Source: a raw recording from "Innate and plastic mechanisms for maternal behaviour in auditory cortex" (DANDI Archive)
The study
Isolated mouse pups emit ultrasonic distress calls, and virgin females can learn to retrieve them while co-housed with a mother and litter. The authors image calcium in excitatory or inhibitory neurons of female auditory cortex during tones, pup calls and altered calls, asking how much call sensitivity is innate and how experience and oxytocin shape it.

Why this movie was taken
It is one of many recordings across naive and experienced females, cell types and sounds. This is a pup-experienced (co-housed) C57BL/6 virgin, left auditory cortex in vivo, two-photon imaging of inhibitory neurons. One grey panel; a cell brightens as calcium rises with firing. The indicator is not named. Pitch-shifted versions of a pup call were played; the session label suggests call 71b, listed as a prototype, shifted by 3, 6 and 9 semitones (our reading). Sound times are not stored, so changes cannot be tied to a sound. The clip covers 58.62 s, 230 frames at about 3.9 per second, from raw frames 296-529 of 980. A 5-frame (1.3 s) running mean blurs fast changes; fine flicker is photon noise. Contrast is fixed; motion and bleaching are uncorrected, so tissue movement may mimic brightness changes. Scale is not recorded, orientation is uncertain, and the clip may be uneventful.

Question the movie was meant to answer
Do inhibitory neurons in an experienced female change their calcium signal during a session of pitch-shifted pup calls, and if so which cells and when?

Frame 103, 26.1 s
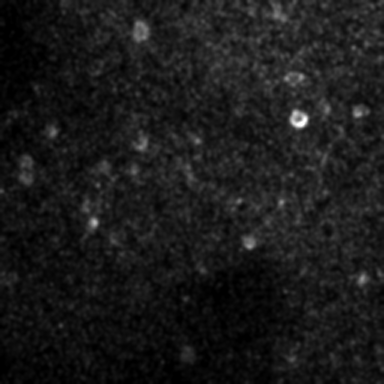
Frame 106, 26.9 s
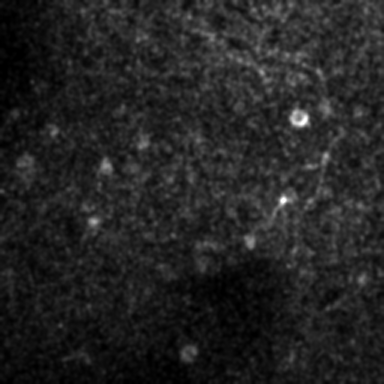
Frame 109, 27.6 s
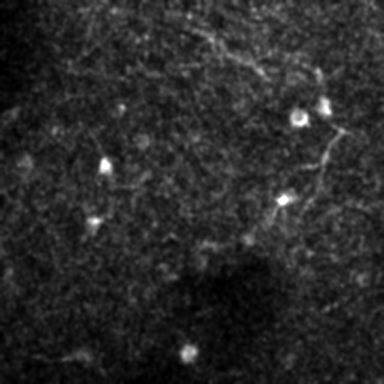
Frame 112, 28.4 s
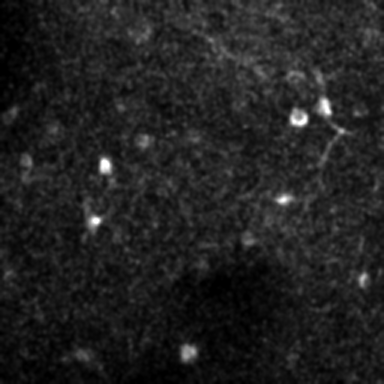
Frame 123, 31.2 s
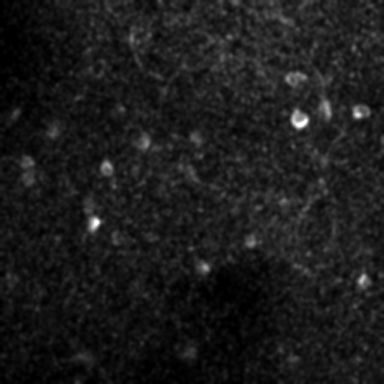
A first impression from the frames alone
Two neighbouring inhibitory cells are quiet during the shared rise and brighten together about half a cycle later. Both cells are weak at 16.9-18.7 s and 48.4-48.9 s, when neuropil and dendrites are or have just been active. Both are bright at 21.8-23.3 s and 51.7-53.5 s; a weaker recovery follows the third rise near 31 s. The steep rises come roughly 4-5 s after the shared onset. Possible causes are suppression with rebound, a late or offset response, or a second unseen stimulus on a 20-frame (5.1 s) grid that these cells prefer; a smaller neuropil rise near 51.5-52 s favours some input then. Upper-cell shape holds while its brightness changes, which weakens a focus explanation. The first and fourth cycles do not show it as clearly.

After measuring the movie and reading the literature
Two inhibitory cells pair up and oppose others
In the hearing cortex of one pup-experienced mouse, two nearby inhibitory neurons rose and fell together in both recordings that show them, and tended to be dim when a third, spindle-shaped cell was bright; their supposed rebound half a cycle later stood clear of the level before the shared rise in only one or two of five cycles.

Most inhibitory cells, dendrites and neuropil in this field brighten together every 40 frames (10.2 s). The first reader saw two neighbours that are weak during that rise and bright half a cycle later. These are three separate claims: a dip, a delayed rise and a pairing.

What could not be tested comes first. There are no sound times, cell types, running or pupil data, unsmoothed frames or axial reference. Nothing here tests a cause, and the cells were chosen after seeing them.

The pairing holds best. The two cells correlate at 0.76, second of 136 pairs among 17 chosen cells, and at 0.69, third of 136, in the only other recording of this field. Both oppose a nearby spindle-shaped cell, the right cell at -0.47 and -0.76. With six focus proxies and the field signal removed, the pairing stays (0.74 and 0.39), but the right cell's opposition falls to -0.24 (p=0.076) and -0.42, and the upper cell's is not significant in either movie. Focus change may therefore contribute.

The dip is present for the right cell in 5 of 5 cycles, including the first and fourth, with its trough 7 frames after onset in four of them. It is there without neuropil subtraction. But its size is unexceptional against other alignments (rank 0.18). In the second recording it occurs in 4 of 5 cycles with scattered troughs and no significant cycle modulation. The upper cell's dip is smaller, and its relation to the shared rise is not significant two-sided in either movie.

The delayed rise is not a rule. Two joint surges are large, but 18-26 frames after onset the upper cell exceeds its earlier level in 2 of 5 cycles and the right cell in 1 of 5. It is not locked in the second recording. Rebound, offset response or a second stimulus is not supported.

Nor is the dip cleanly sound-driven. In the main movie almost half of the right cell's fall is done by neuropil onset, and falls start 6-10 frames earlier. In the second recording it falls twice while the spindle-shaped cell hardly changes. State change or decay must contribute.

Processing: the 5-frame mean widens events by about 2 frames either side and inflates correlations, but cannot create opposite signs or early falls of 6-10 frames. The 58-s excerpt holds only five full cycles, and is the likeliest reason that two surges looked like a cycle rule.

Interneurons opposed by type are known in visual cortex, and tone-suppressed SOM cells in auditory cortex. The source paper's text could not be opened. What remains is one more example: three untyped cells, one mouse, two recordings.

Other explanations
These overlap as mechanisms, so the figures do not sum to 100.
1. Brain state or arousal moving the two groups in opposite directions (about 45%). For: falls lead the neuropil rise in the main movie; published precedent. Against: R's trough phase is 7, 7, 7, 16, 7 frames. Not testable without running or pupil.
2. Sound-evoked suppression, perhaps by VIP-like cells (about 20%). For: R dips in 5 of 5 main cycles and V rises in 5 of 5, though by only 76 in cycle 4. Against: in the second movie R falls by 211 and 316 in cycles where V rises by only 22 and 29; among frames with V low, R-V is only -0.16 in the main movie (-0.42 in the other); sound times unknown.
3. Rebound, offset response or a second stimulus on a 20-frame grid as the cause of brightening (about 8%). For: U's two big steps (83, 201) sit on the grid. Against: other cycles, and the second movie, where U's steps are at 10, 39, 59, 83, 97, 115, 133 and 181.
4. Axial motion as the main cause (about 12%). For: in the second movie one focus proxy follows R (-0.68), U (-0.61) and V (0.71), and six proxies cut U-R from 0.69 to 0.39 and R-V from -0.76 to -0.42. Against: in the main movie U-R stays 0.70 and R-V -0.39; falls are gradual. Light from V may itself affect the proxy, so this is not settled.
5. Neuropil over-subtraction (under 3%) for R: dip remains without subtraction. For U the field correlation is only -0.08 without subtraction, so its anticorrelation with the field does depend on it.

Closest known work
- Nearest, PMC9279161 (opened by passages): typed interneurons imaged together in mouse visual cortex; some subtypes are more active in quiet states and others in alert states, pairwise correlations follow transcriptomic type, and Sncg cells are suppressed by visual stimuli. Same: interneurons co-vary or oppose by group. Differs: visual cortex, identified types, running measured. Left as new here: only that a similar pattern appears for three untyped cells in auditory cortex of one pup-experienced mouse during call playback.
- PMC5767681 (opened by passages): auditory cortex; 16% of SOM cells inhibited by tones before conditioning. So a sound-suppressed interneuron is not new. Differs: 30 s tones, single type imaged at a time.
- PMC6557841 (opened by passages): visual cortex; SST cells split into network-coupled and uncoupled groups. Differs: within-type coupling.
- PMC4460767 (opened by passages): A1 VIP cells are bipolar and respond to sound, under anaesthesia. Supports only the shape argument for V.
- PMC10345144 (opened by passages): typed interneurons in A1 after noise trauma; passages read report no sound-suppressed cells.
- PMC9525174 (not opened): auditory cortex offset responses, by abstract.
- PMC4017628 and PMC5191967: requested, not in the collection.

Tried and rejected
- Locked delayed peak: late window above baseline in 2 of 5 (U) and 1 of 5 (R) main cycles; U not cycle-modulated in either movie, R only in the main one.
- 20-frame grid: fits two U steps in the main movie, fails in the second.
- Lateral drift as the cause: R vs shift -0.24 and 0.36, U 0.09 and 0.01; with shift and two focus measures removed U-R is 0.82 in the main movie.
- Opposition to the field as a general feature: 0 of 201 regions in four movies of other mice. The detector is not very sensitive: it also gave 0 of 47 in rec_15980543, where R was only found as the most negative pair with V (-0.75).
- V as a sufficient driver of R: not supported. R dips in the second movie with V nearly flat.
- A statement in my first version, that cycle 4 has V quiet, was too strong: V rises by 76 there.
- Stable correlations are partly general: the whole cell-by-cell matrix is similar between the two movies (0.49; 0.47 without U-R), so persistence alone is not special to this pair.
- No same-result report in ten literature searches.

